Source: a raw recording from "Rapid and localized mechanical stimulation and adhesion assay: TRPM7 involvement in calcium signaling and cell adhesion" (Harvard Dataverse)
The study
The authors vibrate a soft gel beside human umbilical vein endothelial cells (HUVECs) with a glass probe and record intracellular calcium. One series varies the gel coating; the other, including this file, compares siRNA against the ion channel TRPM7 with non-targeting siRNA.

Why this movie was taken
It is one raw recording of many, made to compare calcium signals between conditions; it was not chosen as an example. The cell received TRPM7 siRNA 2 days earlier and sits on fibronectin-coated 20 kPa polyacrylamide at 37 °C. Left: DIC. Right: same field, YPet/ECFP ratio of the Cameleon calcium sensor (higher = more calcium), log scale: blue ≤1.5, cyan 2.0, green 2.7, yellow 3.7, red ≥5. Brightness follows sensor fluorescence; colour in dim areas is unreliable. Widefield, 40x, about 0.4 µm per pixel (inferred). 32 frames over 587 s, unevenly spaced: frames 1-6 every 30 s (0-150 s), frames 7-24 every 5-9 s (234-347 s), then every 30 s. The stimulus (about 207 Hz, probe about 6 µm from the cell edge) fell in the 150-234 s gap; it was not filmed and its position was not logged. No bleach or drift correction.

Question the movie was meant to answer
Does the calcium ratio in this cell differ before and after the vibration, and if so where, when and for how long?

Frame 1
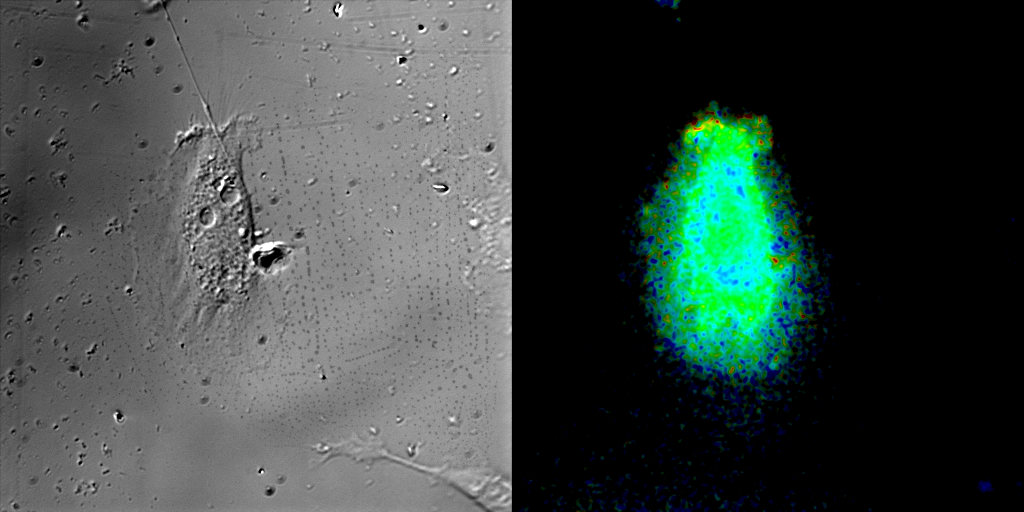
The system is a single spread endothelial cell gripping a fibronectin-coated gel, probably through integrins. A HUVEC like this keeps cytosolic calcium near 100 nM by pumping it out across the plasma membrane and into the ER, so opening a surface channel or ER release channels produces a rapid rise. In Cameleon, calcium-bound calmodulin wraps its M13 peptide, bringing ECFP and YPet into more efficient FRET and raising the ratio. TRPM7, a calcium- and magnesium-permeable channel fused to a kinase, has been proposed to respond to membrane stretch. The experiment asks whether shaking the gel still evokes calcium entry or release after siRNA against it; the frame cannot show how much channel remains.

Before stimulation, the cell appears to be at rest: its thick, granular body reports a fairly even ratio of about 2.0-2.7, with no wave or distinct hot region, although one frame cannot exclude slow oscillation. The ruffled margin at one end, where a long thin process also runs, reads higher, at 3.7 or more in places. This might be locally raised calcium near active membrane, but the margin is thin and dim, so ratio noise or misregistration could explain it. The speckled lamella is equally unreliable. The neighbouring cell has almost no detectable sensor signal, so its calcium cannot be followed.

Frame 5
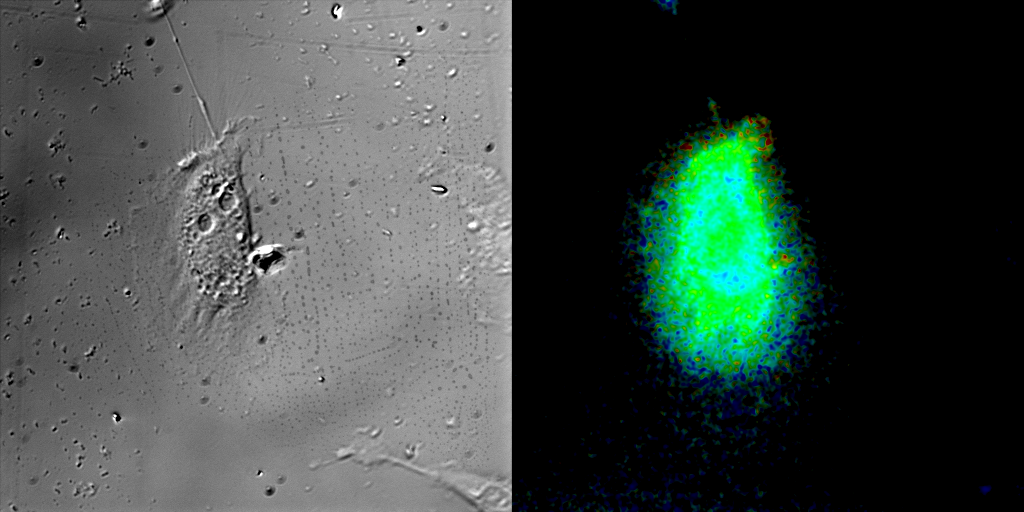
The cell is still unstimulated and shows no calcium transient: by the recording schedule this is frame 5, about 120 s in, despite its label. The Cameleon ratio across the thick body stays mostly between 2.0 and 2.7, and the same slightly lower patch persists. The body creeps marginally upward, which could be a small calcium rise or sensor baseline drift. Any later response must exceed that creep.

The cell edge is far from still. The ruffled margin beside the thin process folds back by very roughly 10 µm at one corner while the opposite corner holds, so the front becomes slanted. Probably adhesions there release and actomyosin pulls the edge in. The bright strip on this margin is gone one frame later, and scattered high pixels simply follow the dim, moving rim, favouring the artefact reading over a sustained local calcium source.

A second neighbour, at the field's edge, pushes a ruffled lamella toward this cell, so protrusion also continues elsewhere.

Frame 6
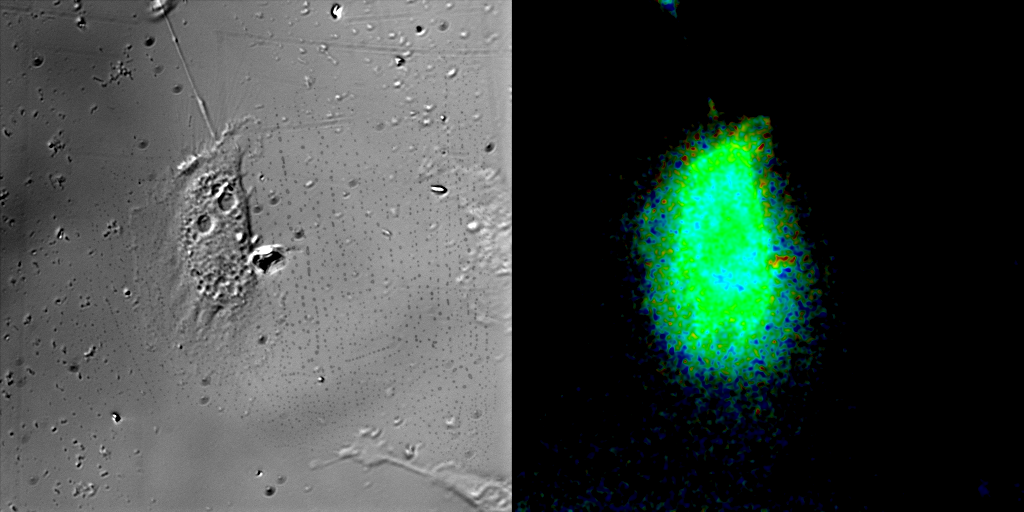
The cell is still at rest in the last frame before the vibration: by the recording schedule this is frame 6, at about 150 s. Across the thick body, Cameleon again reports a ratio of mostly 2.0-2.7, with no wave or spreading rise, and the earlier slight upward creep does not clearly continue. Calcium entry and leak therefore appear balanced by pumping, though 30 s sampling could miss a brief spike.

The lower patch persists in the granular part of the body. Cytosolic calcium should even out over such distances within seconds to tens of seconds, so the patch more likely reflects local organelles, autofluorescence or sensor properties than a calcium gradient.

A short high-ratio streak at the cell's flank coincides with a strongly refractile object there and does not spread inward, so it is probably optical rather than local calcium entry. The ruffled margin keeps its slanted outline, so its retraction has largely paused.

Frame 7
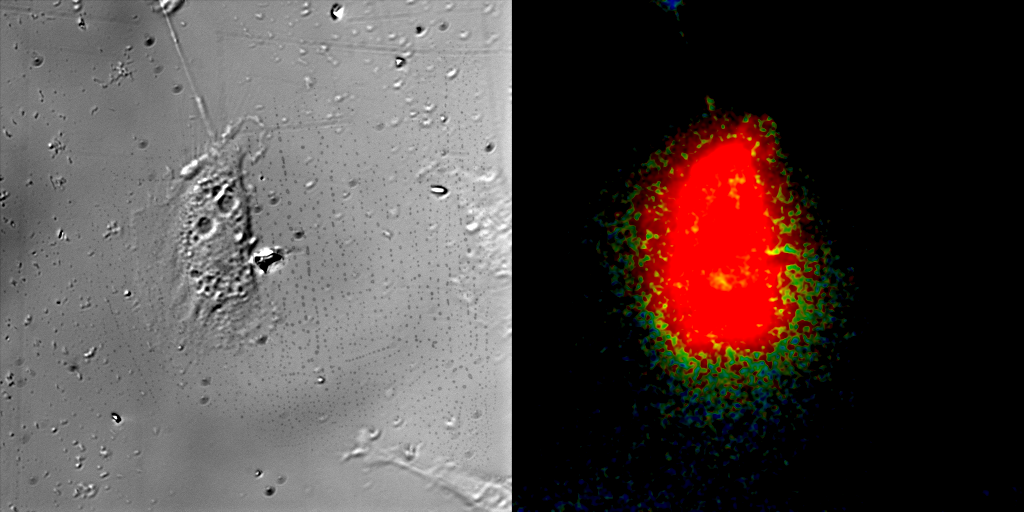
The cell now holds high calcium throughout. By the recording schedule this is frame 7, at 234 s and the first after the vibration. Cameleon has risen from roughly 2.0-2.7 to 5 or above across nearly the whole body, far beyond the pre-stimulus creep. The timing suggests a response to the stimulus, but the onset, starting point and any wave fell in the unfilmed gap, and the saturated scale hides the peak and internal gradients. In untreated HUVECs, such global responses need entry through stretch-activated channels followed by PLC- and IP3-driven ER release (PMC3203865). Here TRPM7 siRNA did not prevent a response: remaining TRPM7 or another mechanosensitive channel could supply the entry. A membrane tear is also possible, though the body stays spread without blebbing or rounding.

The cell has also begun to contract at one end. Opposite the thin process, the broad flat lamella that held its outline before the vibration has withdrawn by roughly 10 µm, wrinkled, and left a thin strand on the gel, probably a retraction fibre. Calcium-activated myosin light chain kinase could drive this, but gel movement may simply have loosened adhesions. A neighbour with almost no sensor signal also withdrew its leading tip by about 10 µm in the same gap. The ruffled margin beside the process, by contrast, shows a clearer arch with small folds.

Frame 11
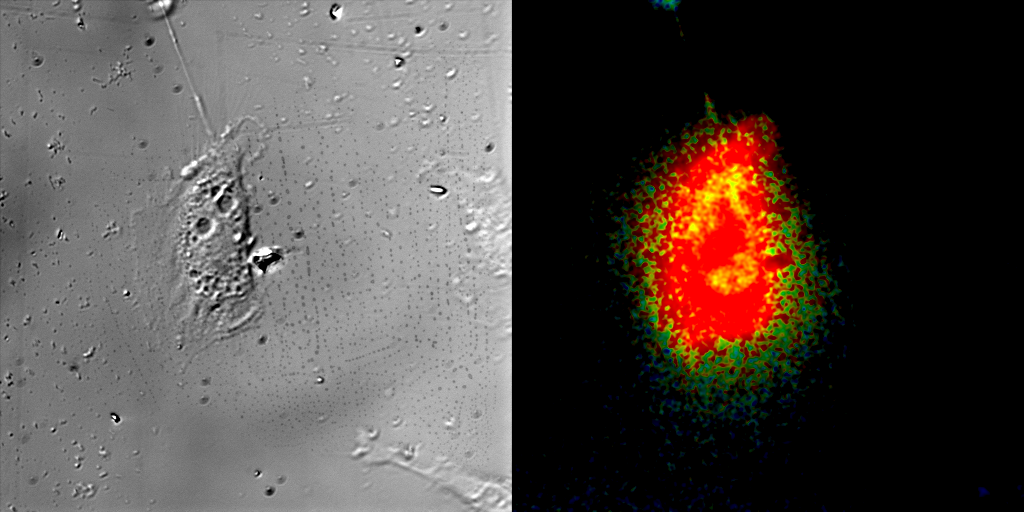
The cell is starting to clear calcium, but slowly. By the recording schedule this is frame 11, at 258 s, 24 s after the last note, yet Cameleon still reads 5 or above across about half of the body. Removal now probably outpaces release and entry, through SERCA refilling the ER and pumps exporting calcium across the plasma membrane. This gradual fall argues against a large tear left open, though not against one that resealed.

The decline shows first in the granular patch and in an arch through the vacuole-rich region, which widen progressively and reach about 4.1-4.2. The smoother centre between them stays saturated. These zones may simply cross the display ceiling earlier because their apparent ratio was already lower, so this need not be a pattern of local pumping.

At the end opposite the thin process, the lamella goes on retracting by several micrometres, gathers into curved folds and sharpens its edge. Because this lamella lay flat and still before the vibration, ordinary ruffling is an unlikely explanation. Calcium-activated myosin or gelsolin-driven actin remodelling would fit, since the retraction runs while calcium is high, but loosened adhesions are also possible. The thin strand left behind stays on the gel.

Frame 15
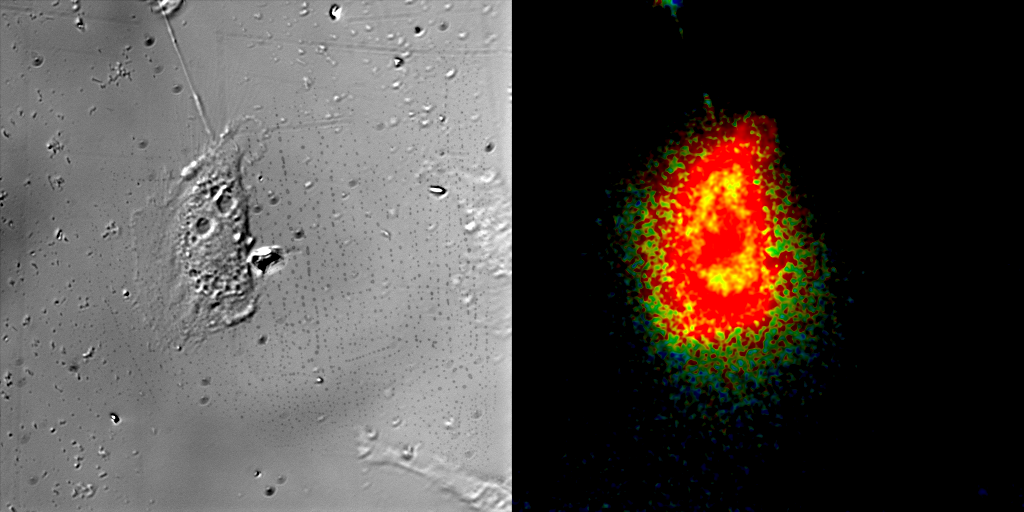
The cell interrupts its calcium clearance with a second, smaller rise, then resumes it. By the recording schedule this is frame 15, at 283 s, 25 s after the last note. Cameleon in the vacuole-rich arch climbs from about 4.1 back to 4.8 within one frame, roughly 6 s, holds near 5 for another, then falls until arch and granular patch read about 4.0-4.1, at or slightly below the previous dip. The earlier steady decline was therefore only one phase of a fluctuating response.

A renewed burst of ER release through IP3 receptors, reinforced by calcium itself, would fit a fast rise and slower pumped recovery; pulsed entry is also possible. A simple resealed tear would not predict this rebound. One rebound does not establish oscillation, and sampling is too coarse to show a wave.

Opposite the thin process, the lamella's folds compact into a thicker, blunter lip nearer the body, probably through actomyosin contraction, while the cell remains spread.

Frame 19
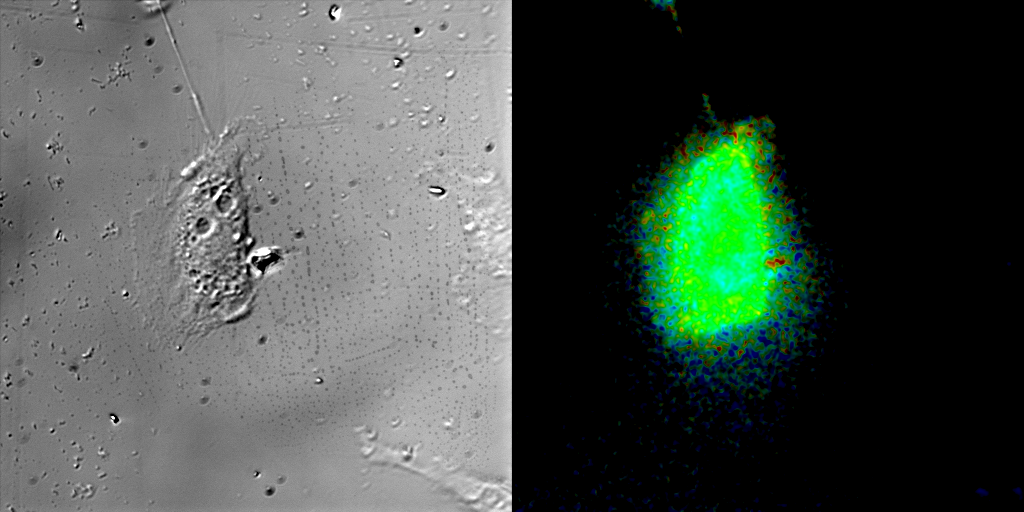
The cell completes most of its calcium clearance without another rebound. By the recording schedule this is frame 19, at 311 s, so in only 28 s Cameleon falls steadily from about 4-5 or above across the body to roughly 2.3-2.8, close to its pre-stimulus range. The observed elevation has thus lasted about 77 s, not counting the unfilmed part. SERCA and plasma-membrane pumps now probably outpace dwindling release and entry, and recovery this complete makes a persistent tear unlikely. This fall is about twice as steep as the first in the arch, which was mostly below the display ceiling both times, perhaps because release or entry was still opposing the pumps earlier.

Centre, arch, granular patch and the end with the folded lip decline together. Each region's excess over its own resting ratio shrinks with a time constant of very roughly 10 s, so the centre and lip end reach low values later only because they start higher. No clearance front crosses the cell, which favours a whole-cell fall over locally faster pumping, and the contrast between regions narrows as it would if autofluorescence diluted the patch's signal.

The folded lip persists and draws in slightly further, so any contraction there has not reversed as calcium fell.

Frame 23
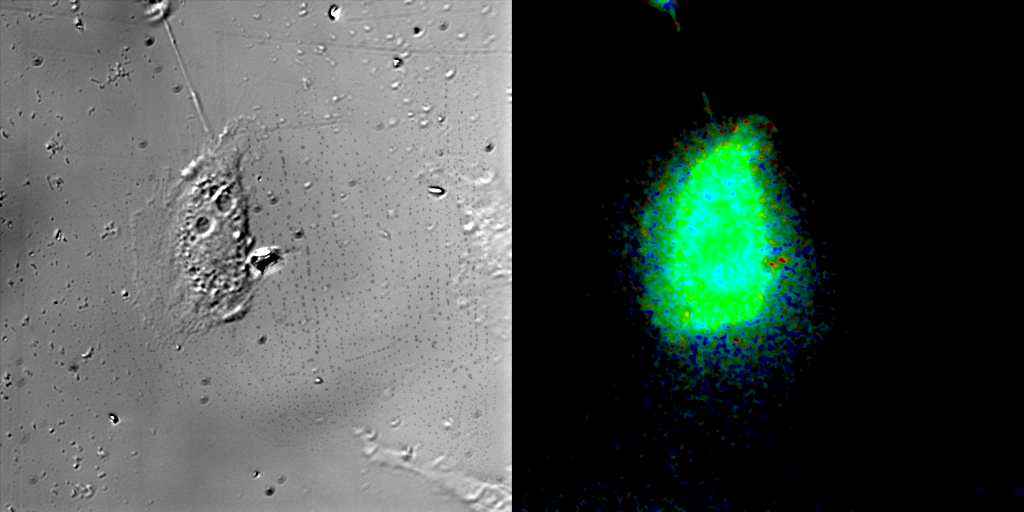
The cell settles back to resting calcium, with entry and leak again roughly balanced by pumping. By the recording schedule this is frame 23, at 339 s. Cameleon slips from about 2.3-2.8 to about 2.1-2.6 across the thick body, matching the last frame before the vibration; it gets there in the first two frames, by about 326 s, then changes little more than the flicker between frames. Slowing is expected because SERCA and plasma-membrane pumps work less hard as calcium nears baseline. No rebound follows, so sustained oscillation is not supported up to this point, though a slow one could still come.

The arch and granular patch stay near 2.2 while the smoother centre and lip end remain slightly higher, near 2.5. A contrast that outlasts the calcium transient again favours local sensor or autofluorescence differences; the centre may be the nucleus, free of autofluorescent organelles, but this is a guess.

The folded lip loses some of its smooth, thick outline and looks more broken up, perhaps as ruffling continues, but the lamella does not spread out again. The cell otherwise stays attached, consistent with survival without lasting membrane damage.

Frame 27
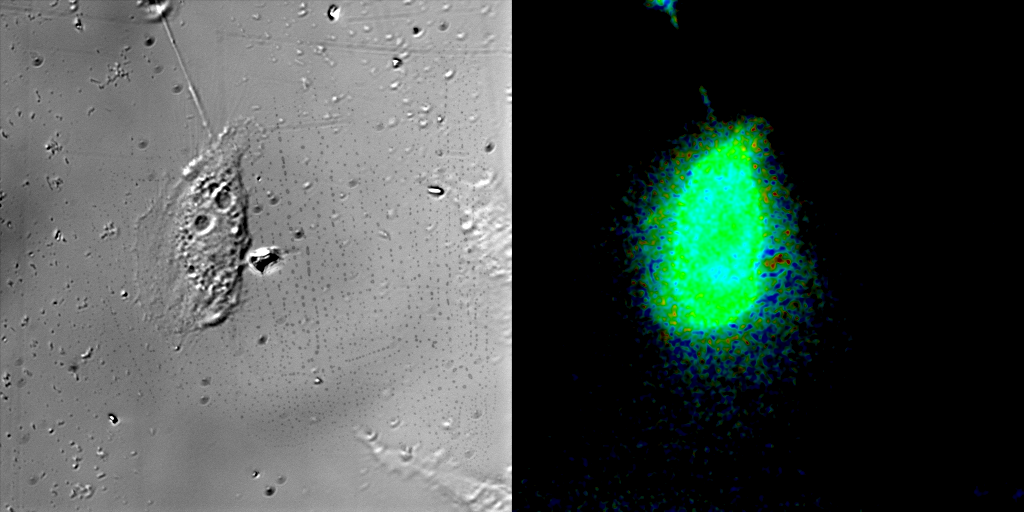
The cell holds resting calcium while its body slowly becomes more compact. By the recording schedule this is frame 27, at 437 s, 98 s after the last note. Cameleon stays near 2.1-2.6 across the thick body, with the same lower arch and granular patch, so entry and leak still balance pumping and the large response appears to be over. Sampling has returned to every 30 s, however, so a rebound as brief as the earlier one, about 20-25 s, could be missed.

At the end with the folded lip, the uneven corner draws in and the body's blunt outline becomes rounder, step by step over the last three frames, so the lip is still being remodelled rather than simply relaxing. This happens without raised calcium; Rho kinase can sustain myosin activity at resting calcium, though that is a guess here. The two large vacuoles keep their size, so this remodelling comes without visible swelling. The cell remains attached and shows no blebbing.

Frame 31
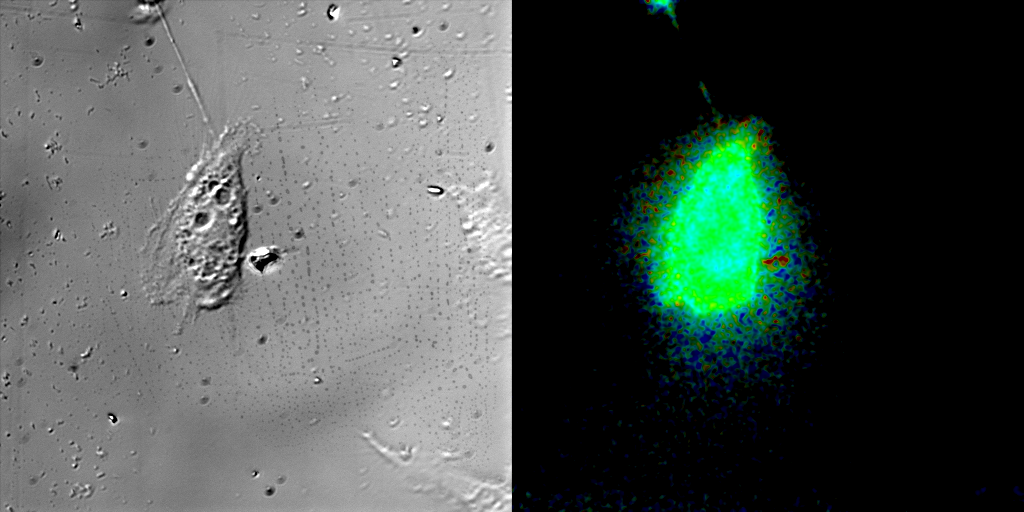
The cell pulls in one end while its calcium stays at rest. By the recording schedule this is frame 31, at 557 s, and Cameleon still reads about 2.1-2.7 across the thick body, with only a few per cent of flicker and the same regional pattern. No rebound appears at 30 s sampling more than 200 s after recovery.

The body's blunt end barely moves until 467 s, then retreats roughly 7 µm in the next 90 s without an obvious pause, and leaves a spike-like strand on the gel, probably a retraction fibre still held by adhesions. The flank lamella also draws inward and gathers into ridges. A hold followed by steady retreat would fit actomyosin pulling once restraining adhesions give way. The opposite end does not clearly advance, so this is local retraction rather than evident migration.

The neighbour at the field's edge also narrows its broad lamella to a thin process, so such remodelling is not unique to this cell. This blunt end is the one whose lamella withdrew across the vibration gap, so its retreat continues a change that first appeared there; whether vibration caused it remains unproven.

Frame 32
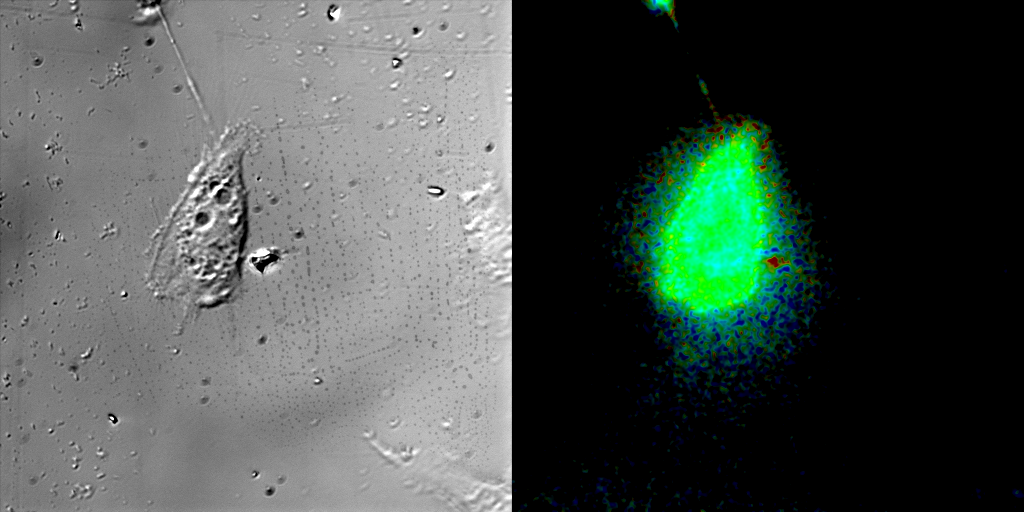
The cell ends the recording at resting calcium while its flank lamella keeps tightening. By the recording schedule this is frame 32, 30 s after the last note, and Cameleon still reads about 2.2-2.7 across the thick body. On the flank, loose folds give way to a straighter, sharper margin running toward the blunt end. Actomyosin tension between remaining adhesions could produce such an edge, although folding of the lamella is also possible. The presumed retraction fibre persists, so some attachment probably remains there.

The ratio therefore differs clearly before and after vibration: the thick body as a whole rises from about 2.0-2.7 to 5 or above by the first post-stimulus frame, stays raised for about 77 s of filmed time with one rebound, and is back at its pre-stimulus level by about 326 s. Onset, origin and true peak remain unknown. One cell without measured knockdown cannot show what TRPM7 contributes.

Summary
Endothelial cells keep resting calcium low by balancing entry and leak against SERCA and plasma-membrane pumps. Vibration through the gel could upset that balance by opening mechanosensitive channels; in untreated HUVECs the global response needs such entry followed by IP3-driven ER release (PMC3203865). On the recording schedule, this TRPM7-siRNA cell rests at a Cameleon ratio of about 2.0-2.7 from 0 to 150 s, while its margin beside the thin process ruffles and partly retracts. By 234 s, the first frame after vibration, the ratio is 5 or above across nearly the whole thick body, and the flat lamella at the opposite end, still until then, has withdrawn by roughly 10 µm. Calcium falls until 258 s, rebounds at 264-270 s, then drops to about 2.3-2.8 by 311 s and reaches its pre-stimulus level by about 326 s. No later rebound appears, though sampling returns to 30 s. The withdrawn lamella folds into a lip while calcium is high and does not re-spread; from 467 s the same end retreats another 7 µm, leaving a probable retraction fibre, and the flank tightens by 587 s. Actomyosin pulling against adhesions probably drives this. The cell remains attached without visible blebbing, and its recovery argues against a lasting membrane tear.

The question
The movie answers partly. Calcium clearly differs before and after vibration: compare frames 1-6 (0-150 s) with frame 7 (234 s). The rise involves the whole thick body; thin margins are too dim to judge. Frames 7-19 show about 77 s of elevation with one rebound (frames 12-13), and frames 19-21 show return to baseline, maintained in sampled frames through 32. Onset, origin and any wave fell in the unfilmed gap, and display saturation hides the peak. The timing suggests that vibration caused the rise, but a spontaneous event in the gap cannot be excluded. Other recordings in the collection vary widely: in typical body ratio, two non-targeting cells went from about 2.0 to 2.9 and from 2.3 to 2.6, and three other TRPM7-siRNA cells reached about 3.1, reached about 2.8 or showed no step. So few cells, without measured knockdown, cannot show TRPM7's contribution.

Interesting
1. Calcium rebounds within about 6 s during clearance, then falls again. Renewed IP3-driven ER release or pulsed entry could explain it. I am confident of the rebound, unsure of the mechanism. Faster unsaturated imaging, with IP3-receptor block or calcium-free medium, would test this.

2. The granular patch and vacuole-rich arch read lower than the smoother centre before, during and after the response, yet all regions decay together. Autofluorescent organelles or local sensor properties are likelier than a lasting calcium gradient; I am moderately confident. Sensor-free cells, nuclear and lysosomal dyes, and calibration at clamped calcium would separate these.

3. The lamella opposite the thin process retracts across the same gap as the calcium rise, keeps folding while calcium is high, and retreats again after recovery. Calcium-activated myosin could start this and Rho kinase sustain it, but gel movement could also have broken adhesions, and an almost unlabelled neighbour withdrew its tip in the same gap. I am confident of the retraction, unsure of its cause. Sham probe placement, calcium chelation, Rho-kinase inhibition and traction-force imaging would test it.

